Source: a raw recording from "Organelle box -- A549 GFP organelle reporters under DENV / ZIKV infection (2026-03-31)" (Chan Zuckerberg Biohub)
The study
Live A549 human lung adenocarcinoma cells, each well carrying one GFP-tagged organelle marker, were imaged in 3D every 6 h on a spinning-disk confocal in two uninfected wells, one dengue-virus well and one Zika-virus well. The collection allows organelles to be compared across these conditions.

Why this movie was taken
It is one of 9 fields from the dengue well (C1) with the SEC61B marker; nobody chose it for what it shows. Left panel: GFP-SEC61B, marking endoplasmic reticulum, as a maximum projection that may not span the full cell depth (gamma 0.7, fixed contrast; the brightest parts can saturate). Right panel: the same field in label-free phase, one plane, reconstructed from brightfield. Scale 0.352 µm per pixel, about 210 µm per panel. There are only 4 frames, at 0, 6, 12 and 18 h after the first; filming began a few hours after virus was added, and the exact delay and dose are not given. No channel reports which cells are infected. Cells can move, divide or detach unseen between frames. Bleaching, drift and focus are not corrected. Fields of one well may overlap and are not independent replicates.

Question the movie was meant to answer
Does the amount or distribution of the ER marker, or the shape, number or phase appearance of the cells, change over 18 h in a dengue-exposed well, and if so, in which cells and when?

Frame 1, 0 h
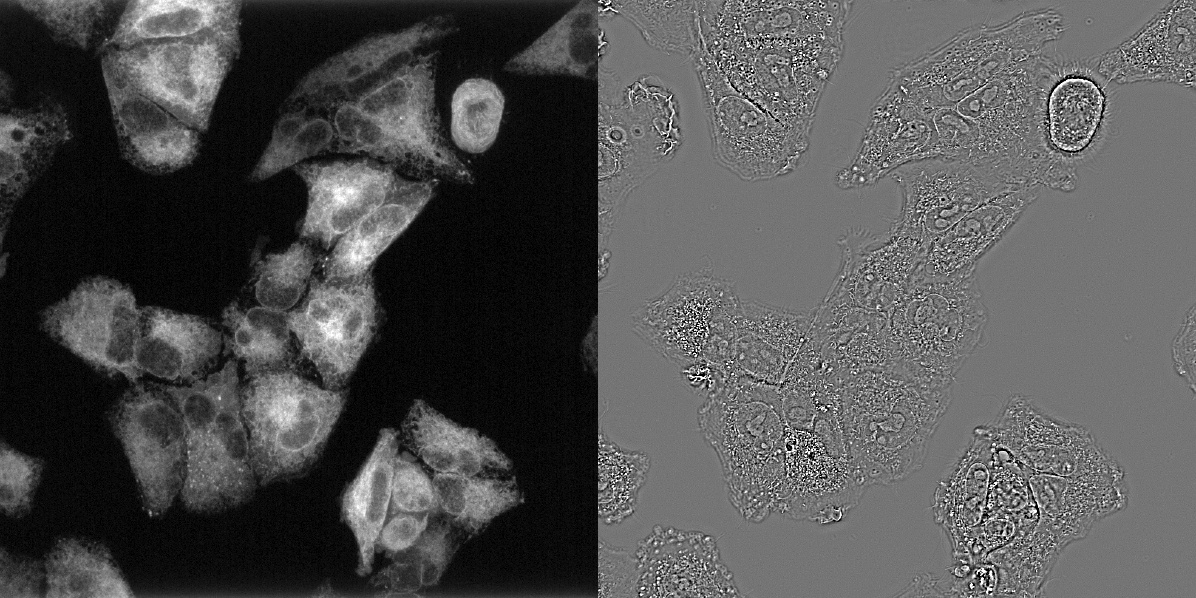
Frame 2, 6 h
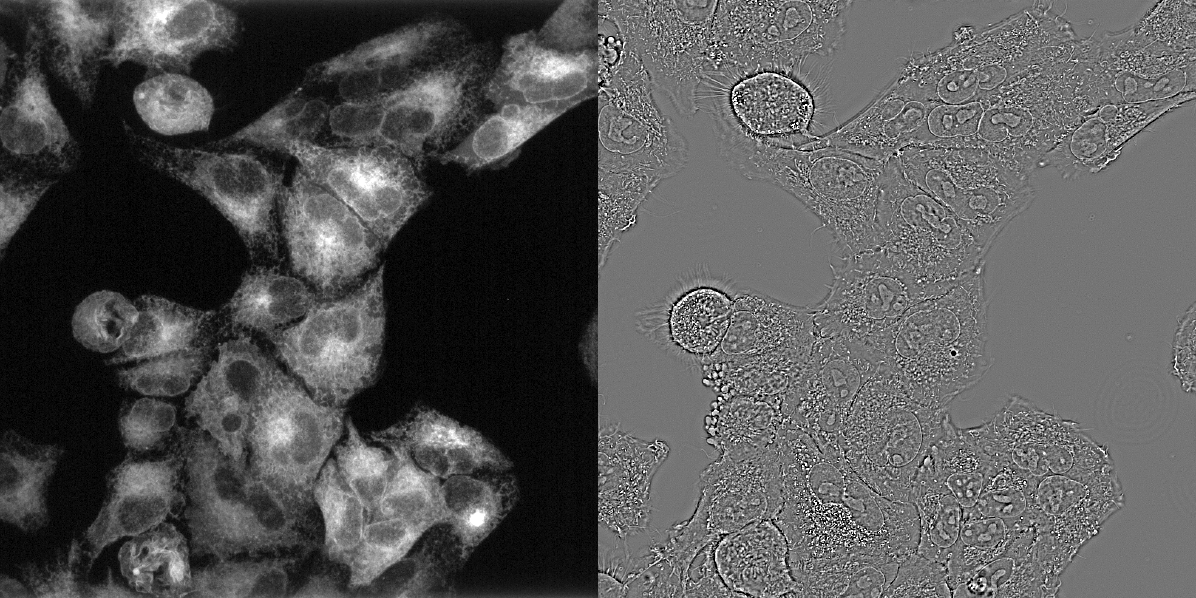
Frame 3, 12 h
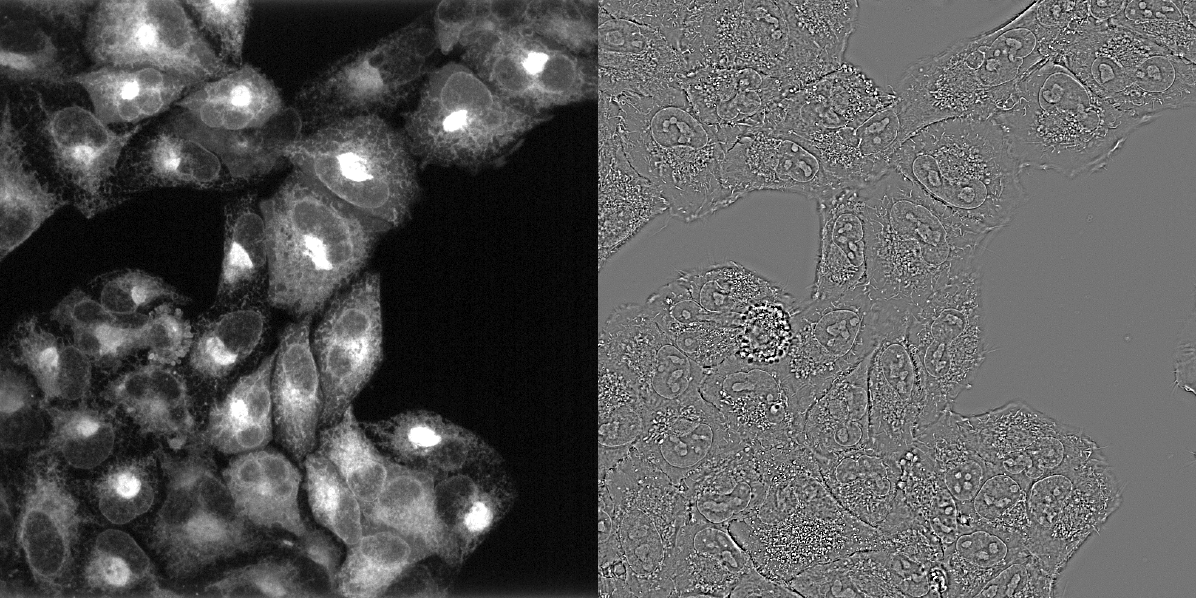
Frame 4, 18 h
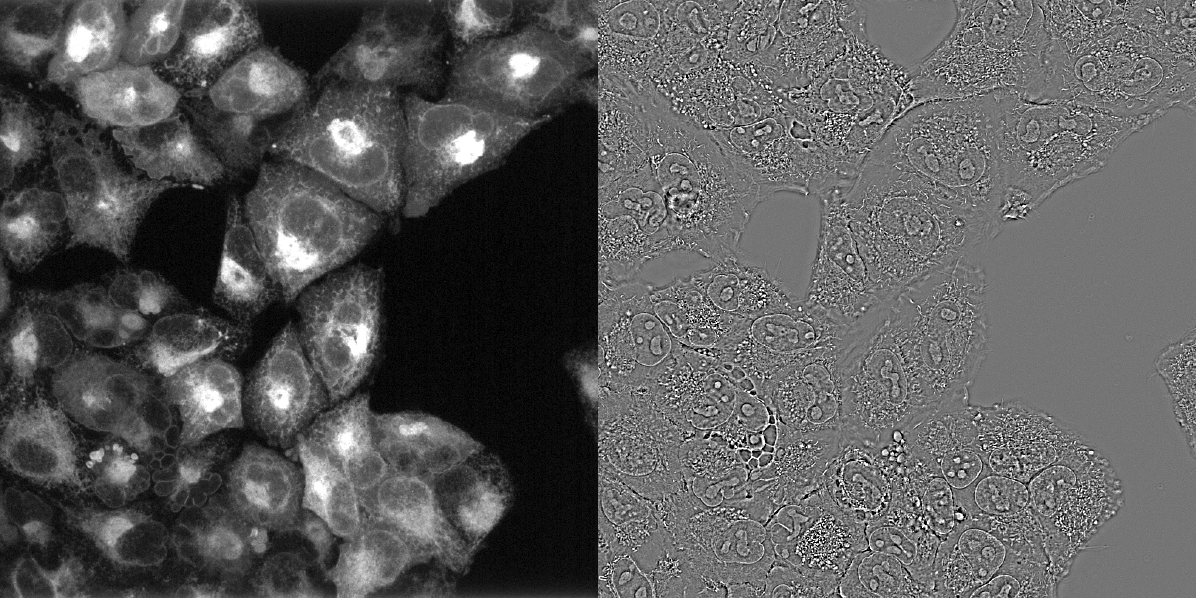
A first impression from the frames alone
The earliest cell to condense its ER is also among the first to loosen it. Frames: this cell already has a compact bright focus at 6 h, when its neighbours have only diffuse patches. The mass is larger at 12 h and much more diffuse at 18 h, with the cell in roughly the same place. Inference: condensation may be a timed cycle (assemble, mature, disperse), with this cell running up to one interval ahead. If so, part of the cell-to-cell difference is timing and not resistance. One leader cell cannot establish the order, and a height change could also dim the mass.

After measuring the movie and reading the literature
An early ER clump loosens; a timer is unproven
In a dengue-exposed well, one cell packed its ER marker into a bright lump beside the nucleus earlier than most neighbours and had spread it out by 18 hours; only about 5 of 46 such lumps were clearly lost or mostly lost between 12 and 18 hours, and equally early cells kept theirs, so a fixed timer is not shown.

Flaviviruses gather ER membrane beside the nucleus, where they replicate. Does such a mass, once made, stay or come apart on a schedule?

What cannot be tested here comes first. No channel shows infection, there are only projections, and frames 6 h apart cannot give a lifetime. The one test of the timing idea that could be run was not significant: 4 of 8 early cells and 2 of 9 later ones lost their masses (p=0.33), hand-chosen and partly of uncertain identity.

The observation itself holds. One cell at the edge of the lower island goes from evenly spread marker at 0 h to a compact mass at 6 h, a larger one at 12 h and a wide loose patch at 18 h. Area above 0.6 of full scale is 0, 37, 69 and 3 µm²; above 0.4 it keeps widening to 111 µm². Summed projected signal varies by about 10% while the surroundings dim and recover, as expected if marker moves within the cell. Neighbours stay saturated at 18 h, so frame-wide focus or bleaching did not cause it. The projection could still have: if the cell became taller, and its outline does shrink, part of the mass may have left the imaged depth.

Masses like this are common in the four dengue fields opened and rare in the one uninfected field (16-30 foci against 1 at 12 h). A viral cause is inferred.

Loss is a minority event. Of 46 masses present at 12 h in three dengue fields, 5 were clearly lost or strongly shrunk by 18 h, with 6 more possible (by eye). Total focus counts do not fall. The target's style, loosening with its ER network kept, was seen once. The other four leave small bright remnants in smoother cytoplasm, perhaps late damage or released tag. My texture number does not separate them cleanly.

A fixed timer fits poorly. Cells as early as the target still hold large masses at 18 h, including the neighbour of the DENV_3 cell that lost its own. The target's upper neighbour, later to condense, shrinks in the same interval.

Formation is known: in live Zika infection, ER clusters converge into a main compartment (PMC10754076), with related work in live dengue (PMC9640912) and A549 cells (PMC13288479). What is left is loss of a formed mass, not reported in the passages read. The record has no paper.

Verdict: a real change in one cell, with a related but different loss in four of 46 masses in the same well. Variable persistence and more than one ending fit better than a timed cycle. Full 3D imaging every 10-15 min with an infection reporter would decide.

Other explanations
1. Height change or the mass leaving the projected depth (about 20%). For: only maximum projections, perhaps not full depth; the drawn outline shrinks from 713 to 576 µm² between 12 and 18 h, which would fit a taller cell. Against: patch texture stays visible and marker reappears around it. Not excluded.
2. Different endings rather than one cycle (about 65%, compatible with the main view). The target keeps an ER-network rim and a loose patch. The other four clear cases end with small bright remnants in smoother cytoplasm; network texture 0.28 to 0.13 in DENV_6 C and 0.20 to 0.11 in the upper neighbour. Against: the texture number also falls in the target (0.20 to 0.15) and in DENV_6 A, which keeps its mass (0.24 to 0.14), so the number alone does not separate types. The smooth state could be late damage or released tag (untested).
3. Ordinary ER rearrangement at an island edge (about 10%). Against: few comparable foci in the one control opened.
4. Focus, bleaching, display artefact (under 5%): simultaneous saturated neighbours.
5. Identity swap (under 5% for the target; higher for several other cells).

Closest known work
Nearest: PMC10754076 (opened by passages). Live ER imaging in Zika-infected HeLa: clusters grow, merge and converge into a juxtanuclear main compartment, more cells and area to 32 hpi; dengue similar. Same: juxtanuclear growth. Differs: small clusters disappear as the central one forms; passages read do not report later loss of the central one. Left as new: only that later loss.
PMC9640912 (opened by passages): live dengue in U2OS, perinuclear ER signal rises over about 20 h; no condense-then-spread in passages read; has the infection reporter missing here.
PMC13288479 (opened by passages): WNV/Zika in A549, one-sided clusters of replication vesicles with ER marker calnexin, 16% of WNV-infected cells at 16 hpi to 80% at 40 hpi. Same: cell line, staggered onset. Differs: fixed cells, not dengue, no later loss in passages read.
PMC7708840 (abstract) and PMC3366941 (abstract): Zika central ER matrices; early dengue ER rearrangement.

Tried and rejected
- My earlier DENV_3 B value at 18 h (peak 0.35, area 0) was measured off target; re-measured, two remnants remain, so this is shrinkage, not emptying.
- Count of all 12 h foci of at least 10 µm² away from frame edges: 48 detections, 46 masses after merging two double detections; scored by eye, not blind, by crop. Clear: main 9 and 11, DENV_3 8, DENV_6 7/8 and 9. Possible, not counted: main 2, 3, 10, DENV_3 15, DENV_6 1/4, 14. Some pairings are unsure because cells move.
- Foci counts at 18 h do not fall (22, 37, 31, 31 vs 16, 30, 23, 29), against general dispersal; median focus area drops in all four dengue fields, but small new foci could do that.
- Texture measure did not separate losing from keeping cells.
- DENV_6 B counts as an early loser in the 4 of 8, but its 6-12 h identity is unsure. The 6 h detector gave many weak hits and rounded cells.
- Frame-wide focus and bleaching rejected.

